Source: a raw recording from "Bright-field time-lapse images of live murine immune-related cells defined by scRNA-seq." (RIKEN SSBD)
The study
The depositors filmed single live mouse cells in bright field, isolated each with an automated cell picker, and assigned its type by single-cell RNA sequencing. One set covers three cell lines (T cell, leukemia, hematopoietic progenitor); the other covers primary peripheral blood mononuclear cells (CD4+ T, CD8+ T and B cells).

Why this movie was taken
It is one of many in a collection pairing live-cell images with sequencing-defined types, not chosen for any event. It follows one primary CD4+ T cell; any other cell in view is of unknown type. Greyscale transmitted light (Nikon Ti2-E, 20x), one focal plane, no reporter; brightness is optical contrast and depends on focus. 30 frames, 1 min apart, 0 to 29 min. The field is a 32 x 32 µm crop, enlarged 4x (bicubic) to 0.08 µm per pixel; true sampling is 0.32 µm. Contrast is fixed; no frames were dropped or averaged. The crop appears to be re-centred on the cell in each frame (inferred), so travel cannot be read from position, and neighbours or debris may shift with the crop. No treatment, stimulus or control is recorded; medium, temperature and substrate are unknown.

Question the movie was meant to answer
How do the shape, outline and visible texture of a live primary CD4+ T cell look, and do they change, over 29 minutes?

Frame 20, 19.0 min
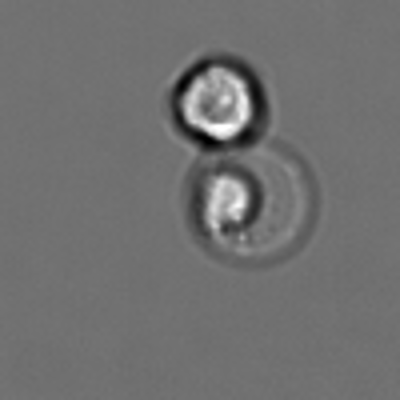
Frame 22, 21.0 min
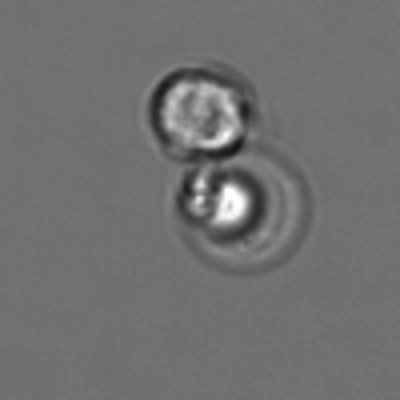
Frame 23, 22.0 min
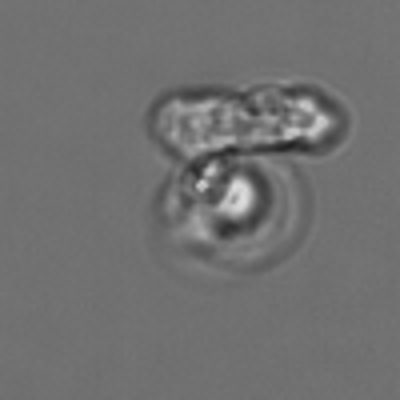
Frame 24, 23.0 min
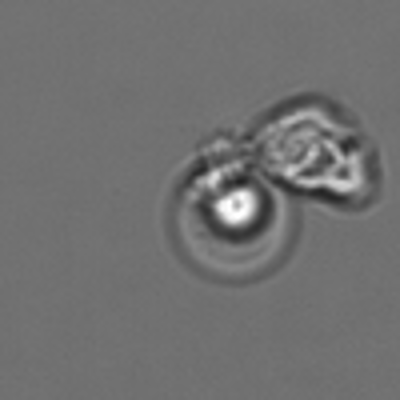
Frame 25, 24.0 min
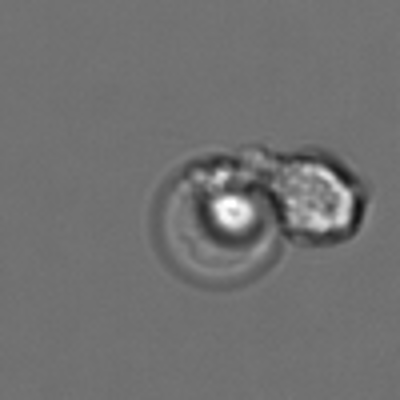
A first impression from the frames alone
Partner's sudden stretch coincides with shell deformation and core turning, suggesting a mechanical link. Seen: between 21 and 22 min the partner lengthens from about 8 to 16 µm along the T cell; in that same frame the shell bulges on the side away from the partner's advancing end. By 23 min the partner has shortened, the shell is circular again, and the core has turned in the partner's direction. The off-centre core then stays on the partner's side to 29 min. Inference: adhesive or frictional coupling could let the motile partner deform and turn a soft, ballooned neighbour. The quick recovery would imply a shell under tension. Flow or tumbling of both cells is another explanation, and the reference position of the crop is inferred.

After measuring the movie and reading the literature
Swollen T cell's core follows a crawling neighbour
In one filmed pair, the off-centre core of a swollen mouse T cell shifted in the same direction as its neighbour in all ten of the neighbour's larger moves, but granules beside the core turned before the neighbour's big stretch, so it is not shown that the neighbour did the turning.

The evidence is one pair of cells and one long stretch, and the key test went against the causal claim. The reader said that core turning before the partner moves would refute it. Granules beside the core turned about 100 degrees between 20 and 21 min, with the partner unstretched and its bearing changed by 3 degrees, and over 19-29 min their steps do not correlate with the partner's (r = -0.23). The core offset was itself drifting from 18 min.

What is seen: the cell at the crop centre, presumably the sequenced CD4+ T cell, swells from 3.4 to about 5.3 um radius into a clear shell round a compact core. Between 21 and 22 min the partner lengthens from 9.8 to 18.1 um, halo included; it is still 14.9 um at 23 min. The shell is out of round at 22 min by about 2.2 um and round a minute later, but this is one of at least five bulges, and the others come without a long stretch. The core offset swings from 157 to 75 degrees in two minutes and stays on the partner's side.

What supports a link: in 10 of 10 partner steps above 10 degrees the core stepped the same way, and step correlation is 0.72 at lag 0. Against this, successive steps share a direction, 3 of 7 large core steps came with an almost still partner, and the correlation falls to 0.41 (p = 0.07) without 21-25 min.

Background texture let crop movement be removed. From 21 to 24 min the partner travelled 14.2 um and the shell 3.1 um towards the same side, 3.3 um when refitted away from the bulge. Yet the shell made its largest later step, 2.6 um, at 17-18 min, away from the partner's direction and without a stretch. Unequal travel argues against flow. A dot in the shell stays put in 7 of 7 frames over 23-29 min, which argues against rigid tumbling then; 21-23 min could not be tested.

Cropping cannot make the angles, which are measured about the shell. A single focal plane could make the second outline at 22 min.

My reading: the cells touch and move together, probably with some force passing between them, alongside turning of the T cell's own. Cause, adhesion and tension are untested. Five other movies show no such pair in the frames viewed. The nearest paper opened, PMC3995717, describes transient lymphocyte contacts in culture. A lead for faster imaging, no more.

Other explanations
(1) Cell-autonomous turning of core and granules, and the T cell's own protrusions making the bulges, with the stretch partly coincident. For: granule turn before the stretch and about 160 deg more over t=25-29; 3 of 7 large core steps without partner movement; four or more bulges without stretch. Against: 10 of 10 same-direction steps. About 35%; can coexist with contact.
(2) Tumbling of the pair as one rigid body. For: core-partner angle stays 31-44 deg over t=21-25 while both turn about 115-120 deg. Against: a dark dot inside the shell is found at 194-205 deg in 7 of 7 frames t=23-29 while the partner moves -78 deg and the core offset -110 deg. Dots could not be followed over t=21-23, so rigid turning during the stretch itself is not excluded. About 12%.
(3) Whole-field flow. Against: partner 14.2 um, shell 3.1 um in the same 3 min; a faint particle did not travel with the partner (by eye). About 3%.
(4) Crop or frame artefact. Crop jumps of up to about 2.6 um per frame are real but measured and removed; angles about the shell centre do not depend on the crop; no repeated frames. One focal plane: focus change or movement during the t=22 exposure could give the faint second outline; not excluded.
(5) The t=22 bulge is the partner's trailing edge over or under the shell: not excluded in one focal plane.

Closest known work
Nearest opened: PMC3995717 (passages): leukaemic B lymphocytes in culture become amoeboid and make frequent transient contacts with each other. Same: motile lymphocytes touching in culture. Differs: B-cell leukaemia, no ballooned cell, no core turning in the passages read. Left as new: one ballooned T cell whose core offset follows a crawling neighbour, mechanism untested.
PMC7028084 (passages opened): Arp3-depleted mouse cytotoxic T cells form blebs about 3 um across that expand in 19 s and retract in 32 s; controls did not. Same: blebbing of primary T cells. Differs: small short-lived leading-edge blebs, no neighbour effect in the passages read.
PMC9337749 (passages opened): bleb review; friction at contacts with neighbouring cells can help position blebs. Differs: zebrafish germ cells, not a lymphocyte pair.
PMC4328143 (not opened; listing): balloon-shaped stable-bleb cells in zebrafish embryos.
PMC3091878 (not opened; listing): forces upon T-cell receptor engagement measured with a force probe.

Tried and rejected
A check: first partner mask broke the cell at t=22 (29 um2), and the disc-based core detector locked onto granules in early frames; neither is used. A check: script error. A check partner values for t=0-2 are unreliable (areas 75-133 um2), so statistics start at t=5. A check: background registration gave steady shifts in two of five other movies (plate4_45, plate7_83) and failed in three, so it is not a general method. A check: lumen-dot tracker mis-locked at t=26 and probably 23; a check lists all dots and finds one at 194-205 deg in every frame t=23-29, but earlier frames have several candidates. Granule angles at t=17-18 have low coherence (0.28, 0.33) and are not used. Literature searches gave no listing of a lymphocyte turning the core of a ballooned neighbour.

